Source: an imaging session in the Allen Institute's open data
# Deep in visual cortex, running amplifies whichever cells the screen has chosen

Fourteen minutes into this session, a mouse began to run while small black and white spots flashed on a screen. Some ninety neurons deep in its primary visual cortex, already busy with the spots, became much busier. Then the spots stopped, and the mouse happened to keep running. Within a few seconds those neurons were nearly quiet, and nineteen others had taken over. They stayed highly active on the empty grey screen for almost a minute and a half, and subsided when the mouse stood still.

That handover sums up the hour. Running did little by itself to most of these neurons. It enlarged their responses to what they saw, and for a few of them the best thing to see was nothing. One group, a tenth of the cells, broke the rule and went quiet during long runs. Those cells also tended to look different under the microscope, which makes them both interesting and suspect.

## The circuit and the experiment

The cells are excitatory neurons at a nominal depth of 434 to 514 micrometres, most likely in layer 5. From other work, pyramidal neurons in this layer gather input from the layers above, from the thalamus and from other cortical areas. They carry the result to the rest of the cortex, the striatum and the midbrain. A change in their gain, meaning the size of the response to a fixed stimulus, therefore changes what much of the brain hears about the visual scene.

The animal was a four-month-old male from the Allen Institute's V1 Deep Dive project. Its excitatory neurons made the calcium indicator GCaMP6s, which brightens after spikes, and six planes were imaged six times a second. Many neurons appeared in several planes, 48 of them in all six, which points to optical cross-talk between planes. The 1,101 outlines came down to about 441 distinct cells, each counted once here. Activity is given in SD, the standard deviation of a cell's own signal over the hour.

The mouse had no task. It saw drifting gratings, either filling the screen or confined to a patch, for two seconds at a time with one second of grey between them. It also saw the spots, 118 photographs at about three a second, a loop of 12 photographs, a 30-second film shown 30 times, and five minutes of grey. It ran for a third of the time, typically at 38 cm/s, and it both ran and rested during nearly every kind of stimulus.

The population was strongly visual, and responded about a tenth of a second after a grating appeared. Judged against shuffled trials, 88% of the cells followed the film and 63% were tuned to the direction or stripe width of gratings. For 32%, the spots revealed a receptive field, the small part of the screen to which a cell responds.

## Each kind of stimulus favours different cells

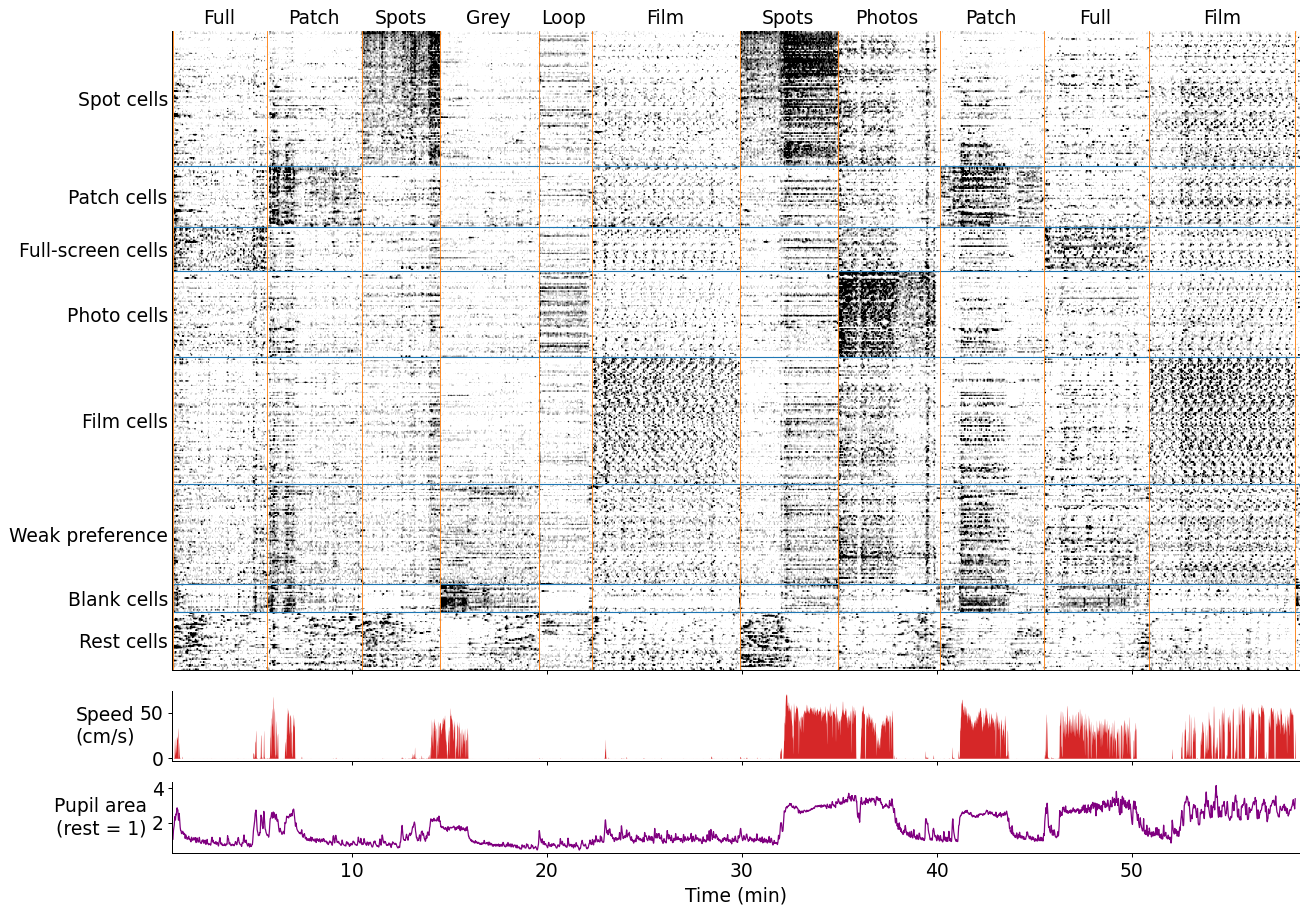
In the figure each row is a neuron, and dark marks are activity. The first five groups are defined by the stimulus that gave their highest average activity while the mouse rested. Spots were best for 93 cells, the film for 88, photographs for 59, the grating patch for 42 and full-screen gratings for 31. These preferences largely survived a change of state. Leaving aside the two special groups at the bottom, 65% of cells had the same favourite during running, where chance would give 21%.

The spot cells are the most striking, because a nearly empty screen kept them busier than one full of contrast. The 59 cells most strongly activated in the first spot block were 1.8 SD above their grey-screen level when the spots returned fifteen minutes later. They were only 0.5 SD above it during photographs and about 0.1 SD during gratings. Conversely, just 8 of the 59 photo cells had a receptive field that spots could reveal, compared with 70 of the 93 spot cells.

These are preferences, and the groups overlap. Nearly half of the spot cells were tuned to full-screen gratings, and a cell that answers only one grating will look quiet over a whole block. Still, a map made with spots and a test made with photographs would describe largely different neurons here. A plausible mechanism is that spot cells favour brief, small changes and are inhibited by contrast around them, while photo cells need input summed over a wider area. The session did not vary size and timing separately, so this remains a guess.

## Running multiplies responses and adds little of its own

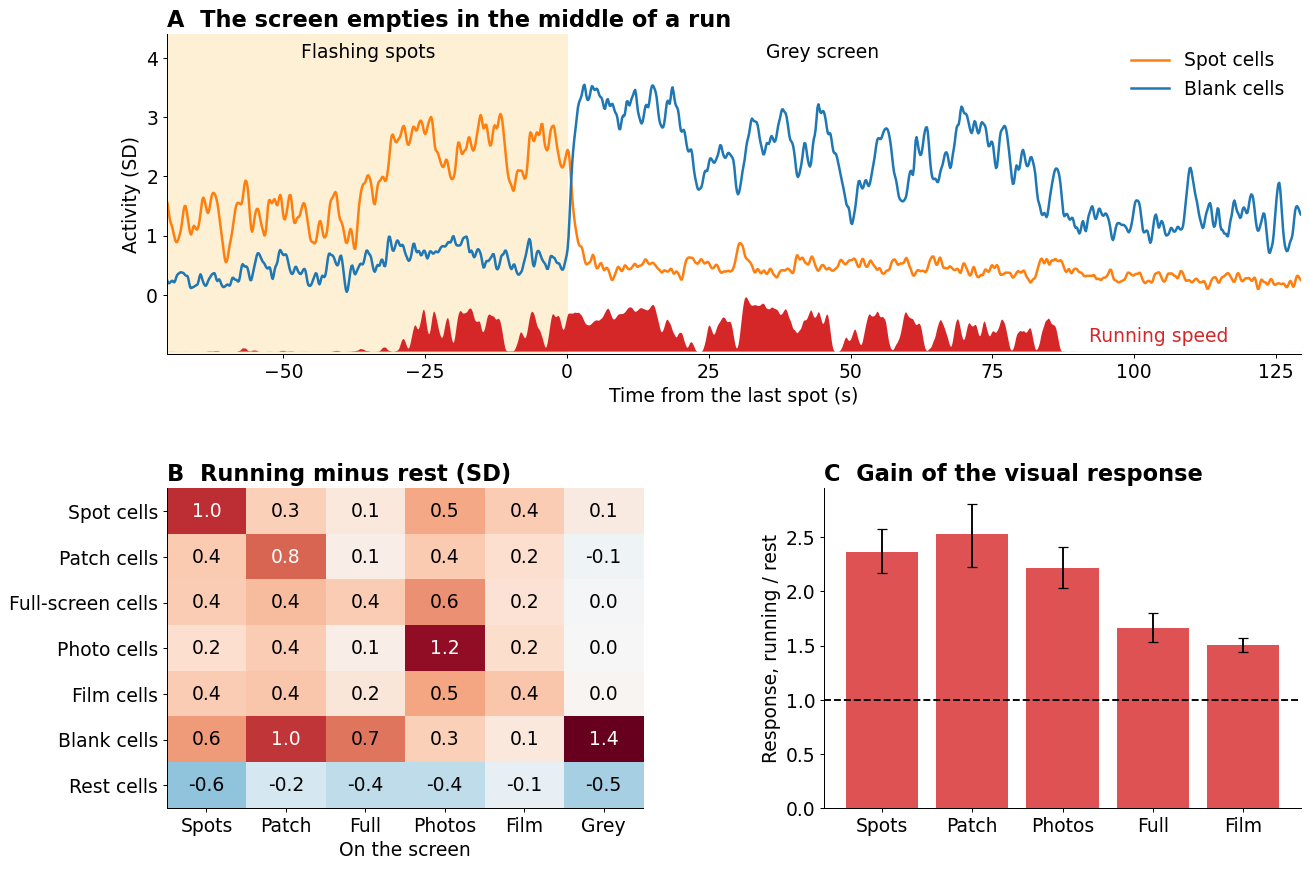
When the spots ended in mid-run, the spot cells fell from 2.5 to 0.5 SD, close to their resting level on grey (panel A). They were halfway down in 1.1 seconds, about as fast as the indicator can fade. The mouse was actually running faster after the change than before it. Across all cells, running on grey raised activity by only 0.05 SD, and as many cells went down as up. Running during photographs raised it by about 0.5 SD, and 88% of cells went up. Removing the glow of surrounding axons and dendrites more aggressively cut this to 0.3 SD and 72%.

The part of the response that distinguished one stimulus from another was unaffected by that glow. It grew 2.2-fold for photographs, 2.4-fold for spots, 2.5-fold for the patch and 1.7-fold for full-screen gratings (panel C). For the film it grew 1.5-fold, or 1.3-fold within the one block that held both states. Brain movement is an unlikely cause, since it would not be specific to particular pictures.

For photographs the change was almost pure amplification. The pattern of which cell answered which picture was the same in both states, with a correlation of 0.98 after allowing for trial noise. Yet one presentation was enough to identify the picture among 118 on 46% of running trials, against about 9% at rest. Gratings benefited too. The direction of a full-screen grating, one of twelve, could be read out on about 70% of running trials and half of the resting ones, most of which came earlier in the hour.

How much a cell responds to running thus depends on what is on the screen (panel B). The cells that gained most in one spot block also gained most in the other (correlation 0.78). The same held for the two patch blocks (0.61), but hardly for full-screen gratings (0.21). Between spots and patch, the correlation was only 0.04 to 0.24. The rule was weaker for film cells and full-screen cells, which gained at least as much during photographs as during their own favourite.

One result seems to run against earlier work. Ayaz and colleagues (2013) found that locomotion weakens the suppression caused by large stimuli, which should favour full-screen gratings. Here the patch gained more, in both halves of the session. But its pattern of responses also changed between states (correlation about 0.7), so this was more than amplification. Gaze could contribute: the patch was not centred on the receptive fields, and these shifted by about half a spot's width during running.

A likely mechanism for the gain is a modulator that makes cells more responsive without making them fire. Pakan and colleagues (2016) found that excitatory cells in the upper layers largely ignore running in darkness. Yogesh and Keller (2024) showed that acetylcholine-releasing axons signal locomotion, and that stimulating them enlarges layer 5 responses without driving activity on its own. This session fits that account, although acetylcholine was not measured. Some gain could also come from the eye and thalamus, since the pupil roughly doubled in area during runs.

## Nineteen cells report an empty screen

The cells that took over on grey made up 4% of the population. At the handover they rose from 0.6 to 3.2 SD, getting halfway in under a second. They averaged 2.5 SD while the mouse ran on grey and 1.1 SD while it rested there. During photographs, even with the mouse running, they managed only 0.6 SD. They rose again at the end of all five other blocks of spots, photographs or film, though only weakly after the loop.

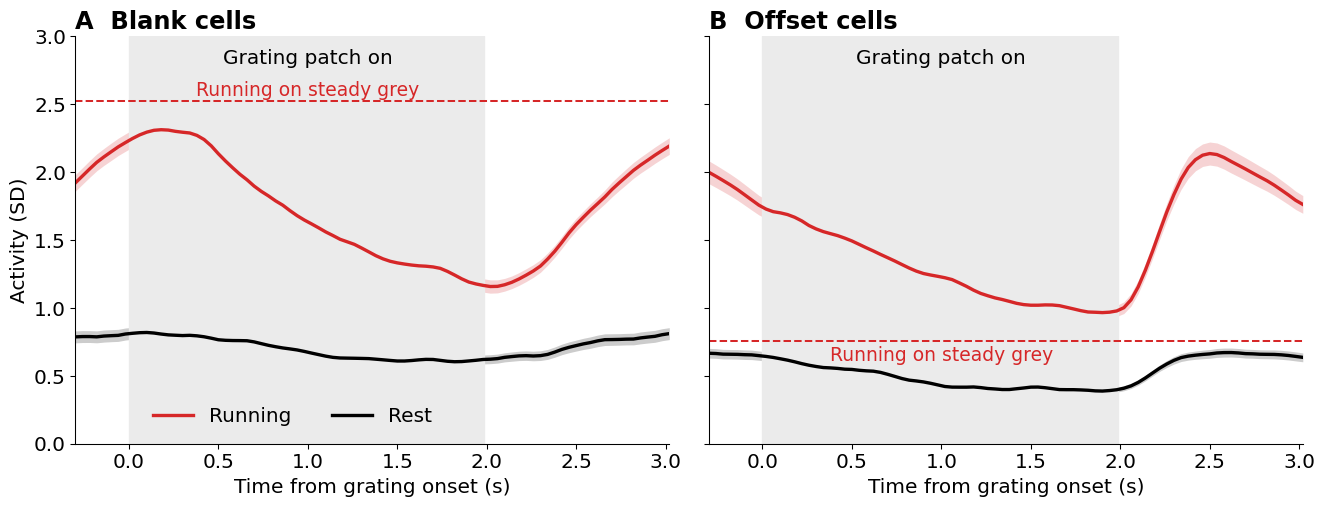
Gratings, which played no part in picking out these blank cells, confirmed their character. Full-screen gratings lowered the signal of 15 of the 19, compared with 10% of the other cells. As a group they fell for all 24 combinations of direction and stripe width, and the patch alone was enough to push them down (panel A). In each grey gap they climbed back towards their steady grey level. That climb was about 2.5 to 5 times larger during running, so their boost on grey was not just an accident of when the mouse chose to run.

Such neurons are called suppressed-by-contrast cells, and have long been reported as 1 to 5% of cells in the visual pathway. In mouse visual cortex, a major source is the VIP class of inhibitory interneurons, which are also active during running (Millman and colleagues, 2020). The cells here carry a label for excitatory neurons, so the signal appears to be present in deep excitatory cells too. They may inherit it from the thalamus. Alternatively, they may receive steady, arousal-dependent excitation that any pattern cancels through local inhibition. Either would explain why running seems to drive them directly: on grey, their input is already on.

## Other cells mark the moment a grating ends

A further 67 cells, 15% of the population, became active just after gratings disappeared. They differed from blank cells in timing and in what they signalled. Panel B shows the 46 identified with full-screen gratings, responding to the patch. During running they were halfway to their peak about a quarter of a second after the grating vanished, and peaked at half a second. Blank cells took 0.6 seconds to get halfway, and were still climbing when the next grating arrived.

The offset cells reached 2.1 SD, far above their 0.75 SD during running on steady grey. They were therefore reporting a change, and were not simply returning to a high baseline. Running enlarged this response about fourfold after the patch, and twofold after full-screen gratings. It carried little information about what had vanished: it depended on the grating's direction or stripe width in only 1 of 50 cells with an offset response to the patch, and 6 of 46 for the full screen.

An unselective burst at the end of a stimulus suggests a rebound from inhibition pooled over all orientations. A transient input from the thalamus would serve as well. These cells also complicate any count of suppressed neurons. Of 56 cells whose signal fell during full-screen gratings, blank cells included, 42 rose just afterwards, and in many the fall may be only the fading of the previous burst.

## The gain may not need running

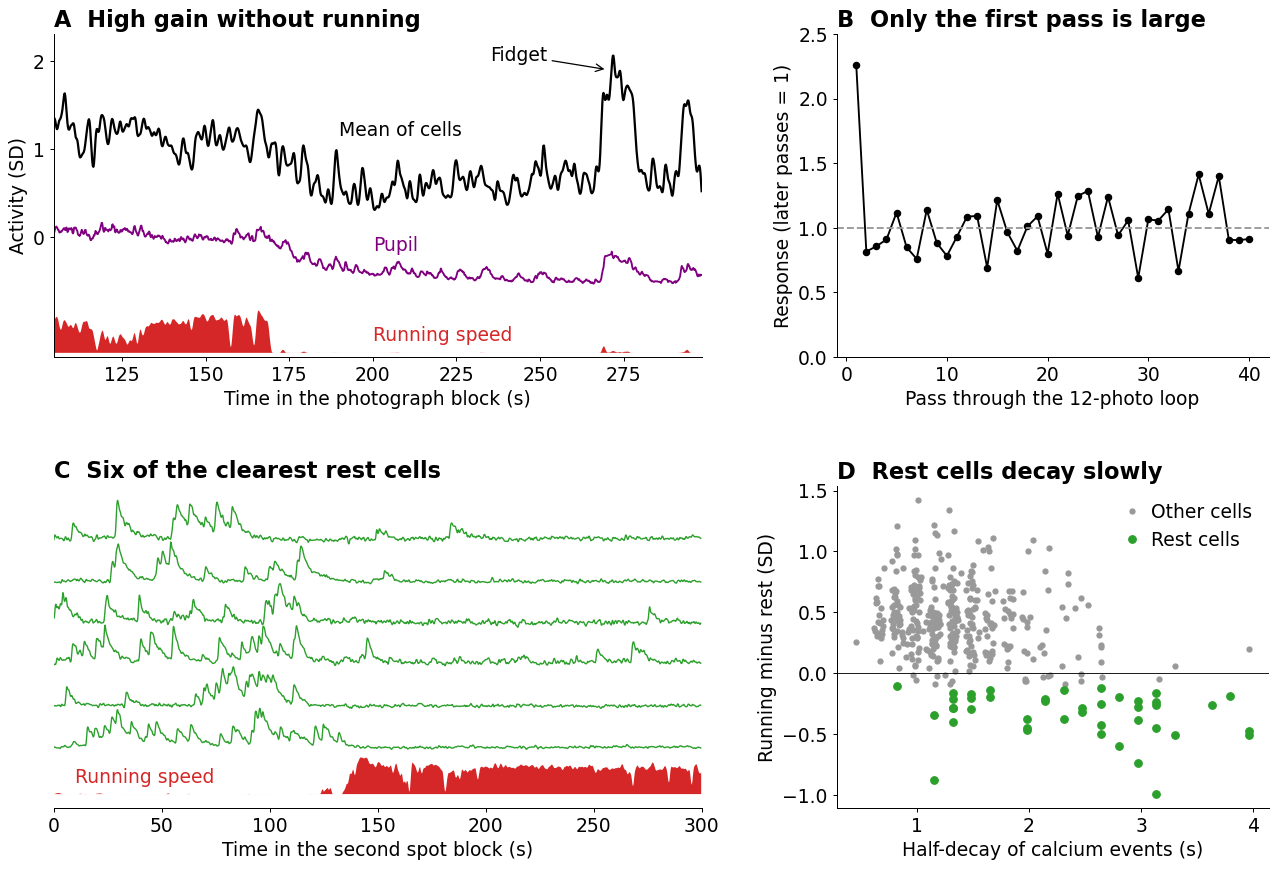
Late in the photograph block, after more than a minute of rest, the mouse fidgeted twice (panel A). The wheel moved at under 2 cm/s on average, topping 5 cm/s for only about a second, and the pupil widened but stayed well short of its running size. For those 12 seconds, covering 38 pictures, the picture-specific response was 2.4 times its resting size. That matches the 2.2-fold gain of a sustained run. It also shows that the weak responses late in the block were not fatigue, since the cells could recover at once.

Two events are thin evidence, and most other spells of wide pupil without running raised activity only partway to the running level. They do suggest that the controlling signal is a state of arousal or readiness to move, which can reach full strength at almost no speed. A burst of acetylcholine or noradrenaline is the natural candidate.

## Responses drop after a first look, then hold

The loop of 12 photographs began after five minutes of grey, with the mouse standing still. On the first pass, lasting under four seconds, the picture-specific response was 2.3 times its later average (panel B). By the second pass the excess was gone, and 38 more passes brought no further decline. This could be fast adaptation, such as the depression of rested synapses. However, when the pictures appeared the wheel twitched and the pupil more than doubled in area, and the excess is the same size as the arousal gain. A brief startle would explain it equally well.

A slower decline appeared during long runs. In five stretches of mostly running, lasting two to six minutes, mean activity above the grey level fell by roughly 20 to 70% from the first half-minute to the last, while the pupil stayed wide. Speed also fell in four of the five. The stimulus-specific response was sturdier, losing about 10% for photographs, under 20% for spots and almost nothing for full-screen gratings, though perhaps more for the patch. Two of the stretches belonged to a single run: when photographs replaced the spots, activity doubled at unchanged speed and then sank again. The fade can therefore follow a new stimulus as well as a new run, and may reflect adaptation or a passing surge of arousal.

Over the hour there was no sign that the cells were wearing out. With the mouse at rest, the film evoked a response 1.1 times as large in its second block as in its first, about half an hour earlier. The pattern across cells was nearly the same, with a correlation of 0.89 after allowing for noise.

## A slow, bright minority goes quiet during runs

Forty-two cells, two of them also blank cells, were less active during running (panel C). Their large calcium events fell from 1.6 to 0.8 a minute, while those of ordinary cells rose from 1.0 to 1.9. The trait was fairly stable. Of 32 cells suppressed in the first half of the session, 23 were suppressed in the second, against 9% of the others. Brief runs and fidgets did not reliably silence them. A shift of focus during running is an unlikely explanation, because their baseline brightness hardly changed while their large events thinned out.

These rest cells differed in other ways. Only 14% were tuned to gratings, compared with 68% of the rest of the population. Their events took a median of 2.5 seconds to fall by half, against 1.3 seconds (panel D). Their cell bodies were no larger, but they were brighter, and somewhat more often glowed in the centre, where the nucleus should be dark.

There are two readings. They could be a distinct kind of layer 5 neuron that fires long bursts during quiet wakefulness and stops when the cortex becomes steadily active. But a filled nucleus is a recognised sign of an unhealthy indicator load, and more indicator is thought to slow the signal (Dana and colleagues, 2014). An overloaded cell might report only its largest bursts, so that a switch from bursts to regular firing would look like silence. Brightness alone does not produce the trait, since other bright cells were tuned as often as usual. Even so, this recording cannot establish a cell type. It does show that the cells suppressed by running were disproportionately those whose signals are hardest to interpret.

## What the session adds up to

In this one mouse, the stimulus determined which deep neurons were active, and behavioural state scaled their visual responses by about 1.5 to 2.5. The amplification extended to cells that signal the end of a pattern and cells that signal its absence. If these neurons project as other layer 5 cells do, their targets receive a stronger version of much the same message when the animal is aroused, including the message that nothing is there.

The evidence rests on a handful of long runs, mostly in the second half of the hour, and on just one run on steady grey. The layer is inferred from depth, the projection targets are unknown, and calcium is an imperfect measure of spikes. The proposed roles of acetylcholine, inhibition and the thalamus come from other work or are guesses.

